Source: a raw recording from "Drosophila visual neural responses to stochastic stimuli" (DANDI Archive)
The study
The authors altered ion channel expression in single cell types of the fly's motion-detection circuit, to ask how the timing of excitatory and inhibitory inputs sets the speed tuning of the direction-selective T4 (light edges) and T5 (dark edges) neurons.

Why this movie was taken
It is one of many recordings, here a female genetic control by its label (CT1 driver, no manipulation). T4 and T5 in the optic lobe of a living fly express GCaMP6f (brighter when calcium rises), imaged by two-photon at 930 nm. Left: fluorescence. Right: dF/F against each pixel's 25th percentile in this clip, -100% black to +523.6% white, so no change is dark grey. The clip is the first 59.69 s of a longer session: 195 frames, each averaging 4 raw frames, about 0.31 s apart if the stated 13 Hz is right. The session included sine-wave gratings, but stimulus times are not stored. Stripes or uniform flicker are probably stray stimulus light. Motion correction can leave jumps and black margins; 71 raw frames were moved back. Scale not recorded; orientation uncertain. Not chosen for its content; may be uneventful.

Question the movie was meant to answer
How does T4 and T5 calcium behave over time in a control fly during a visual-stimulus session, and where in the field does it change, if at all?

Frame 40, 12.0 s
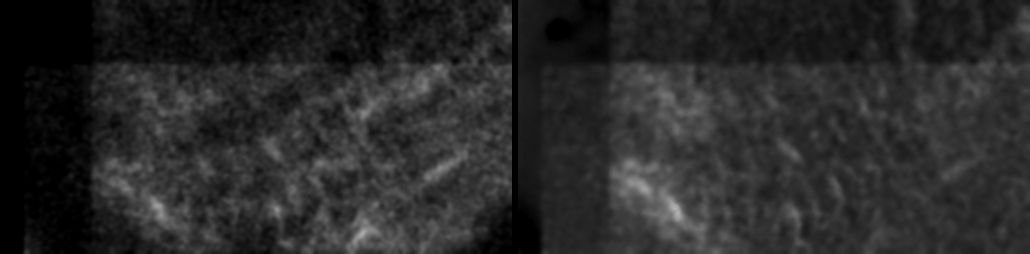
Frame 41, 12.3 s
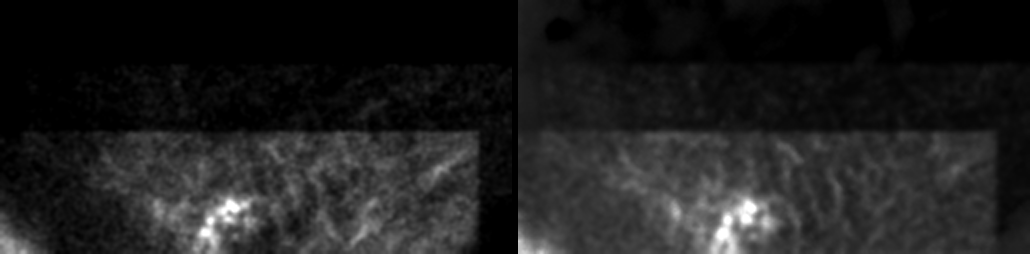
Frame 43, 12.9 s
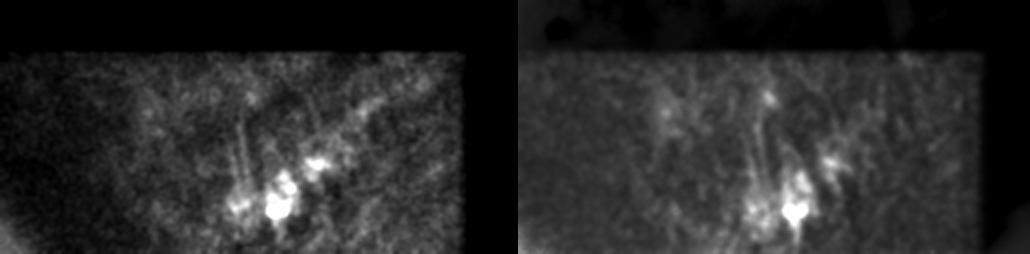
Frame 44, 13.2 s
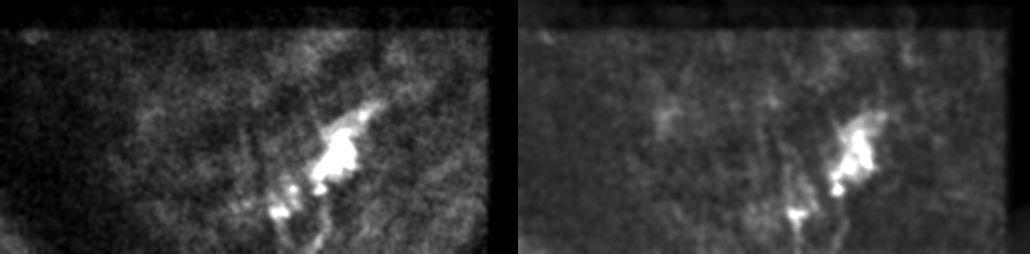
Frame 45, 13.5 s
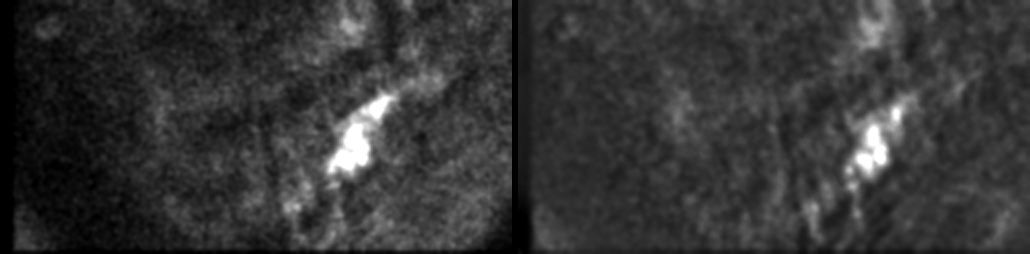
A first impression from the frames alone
Inward and outward waves run in separate neighbouring rows. Seen: at 12.3-13.5 s and 24.3-25.5 s the sites step inward along the lower row; at 33.8-35.4 s and 45.8-46.8 s they step outward along the row just above. Known: adjacent lobula plate layers hold T4/T5 terminals with opposite preferred directions. Inference: the rows are two such layers in one optical plane, so this unlabelled-by-subtype recording may allow subtype sorting by position alone.

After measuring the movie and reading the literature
Opposite-moving activity waves use separate neighbouring layers
In four of six flies, waves of activity sweeping opposite ways ran along two separate neighbouring strips of motion-detecting brain tissue, as textbook layer anatomy predicts, although what the fly saw and which layers these are was not recorded.

Two tests that would settle this cannot be run: no layer marker and no stimulus direction is stored. Two of the six flies also fail the segregation test. What follows is limited accordingly.

T4 and T5 neurons report the direction of visual motion. Each comes in four kinds, and each kind ends in its own lobula plate layer (PMC7069908). The first reader saw waves running opposite ways along two neighbouring rows and proposed that the rows are two such layers.

In the main movie the observation holds for 4 of 4 waves. After registration, leftover shift is at most 4 native pixels. Two waves travel up-right along the lower row and two down-left along the upper row, 21-24 pixels apart. Overlap of the most active pixels is 0.61 and 0.40 for same-direction waves and at most 0.01 for opposite ones. Row positions persist in frames without correction margins, although that thinner sample gives 0.07 for A-B and 0.24 for A-C, since it misses most of waves A and B. Averaging and smoothing blur time and edges but cannot make such a gap.

Across six flies, activity shares its timing in all six (mean correlation 0.50, 99.9% chance level 0.22), so it is stimulus-locked. Rows separate cleanly in four (offset 24-32 pixels, p at most 0.02; opposite overlap at most 0.03). In rec_15982942 and rec_15982201 they do not beat random windows (p 0.13 and 0.105). Direction has the expected sign in 22 of 24 cases; the two failures are in those same flies.

The best explanation is ordinary anatomy made visible: a stimulus sweeping one way then the other, read out by the layer that prefers each (about 90% for the clean flies). Spontaneous waves and displacement do not fit; T4 against T5 does not explain the reversed order. Layer identity, stimulus kind and direction are inferred. A patch active in both strong waves might be dendritic, but is unidentified.

Sorting subtypes by position alone is only partly supported: two directions of four, in four flies of six, and Henning et al. found tuning varying within layers (PMC8769539).

The biology is already known. Henning et al. are the nearest work opened; PMC5047565 also shows direction-specific sublayers. The source paper could not be opened; its abstract does not mention layers. What remains is practical: the shared opening activity might help align recordings that lack stimulus times.

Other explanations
1. Leftover brain displacement: excluded for the main movie. Shift at most 4 px against a 21-24 px gap; row positions persist in margin-free frames. Under 1%.
2. Focus change exposing another depth: unlikely; resting strands still match at 0.60-0.86 and the geometry recurs in four flies. Not directly testable in one plane. About 3%.
3. T4 (light) against T5 (dark) rather than direction: weak. T4 and T5 share layers (PMC7069908), and polarity would not explain reversed order. About 2%.
4. Spontaneous waves: opposed by locking across six flies. Under 1%.
5. Stray stimulus light: does not fit disjoint rows on the tissue. Under 1%.
6. One row terminals and the other a dendritic layer: possible, but each row is little active in the opposite sweep. About 3%.

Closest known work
Nearest opened: PMC8769539 (Henning et al. 2022; passages): GCaMP6f in T4/T5 terminals, ON and OFF edges in eight directions, units mapped onto layers A-D in single planes. Same: indicator, terminals, layer-wise sorting of a pan-T4/T5 recording, opposite tuning in adjacent layers. Differs: known directions and six functional subtypes; tuning varies within a layer, which limits sorting by position alone. New here: nothing biological, only that the pattern can be seen in archived clips without stimulus times.
PMC7069908 (passages): review of Maisak et al. 2013; a different direction in each of four layers, T4 and T5 sharing layers. Gratings rather than timed sweeps.
PMC5047565 (passages): T4/T5 terminals activated in specific sublayers by four cardinal directions.
PMC3332379 (abstract only): T4/T5 stratify in layers and likely feed tangential cells.
PMC8371135 (passages): inputs to T5 and receptive fields, not layer waves.

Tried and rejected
Row offset as leftover displacement: rejected. Timing private to this fly: rejected. Random-window null: passed by 4 of 6 flies, failed by rec_15982942 and rec_15982201.

Raw-data handling: the clip averages 4 raw frames and smooths by 1 px, which blurs time to about 0.31 s and can blend shifted frames at margins, but cannot create a 21-24 px gap or reverse wave order; rows persist in margin-free frames. The single optical plane is a slice, so out-of-plane rows are unseen. The 60 s excerpt gives two sweeps each way. The 25th-percentile baseline lies under both rows alike and would not reverse order (inference).

Further rows at 8.5-11 s and about 57 s: no clean four-layer map. Black-margin jumps following the bright wave: seen within waves A and C, but over all listed frames vertical rho 0.18 (p = 0.14) and horizontal -0.54, so only suggestive.

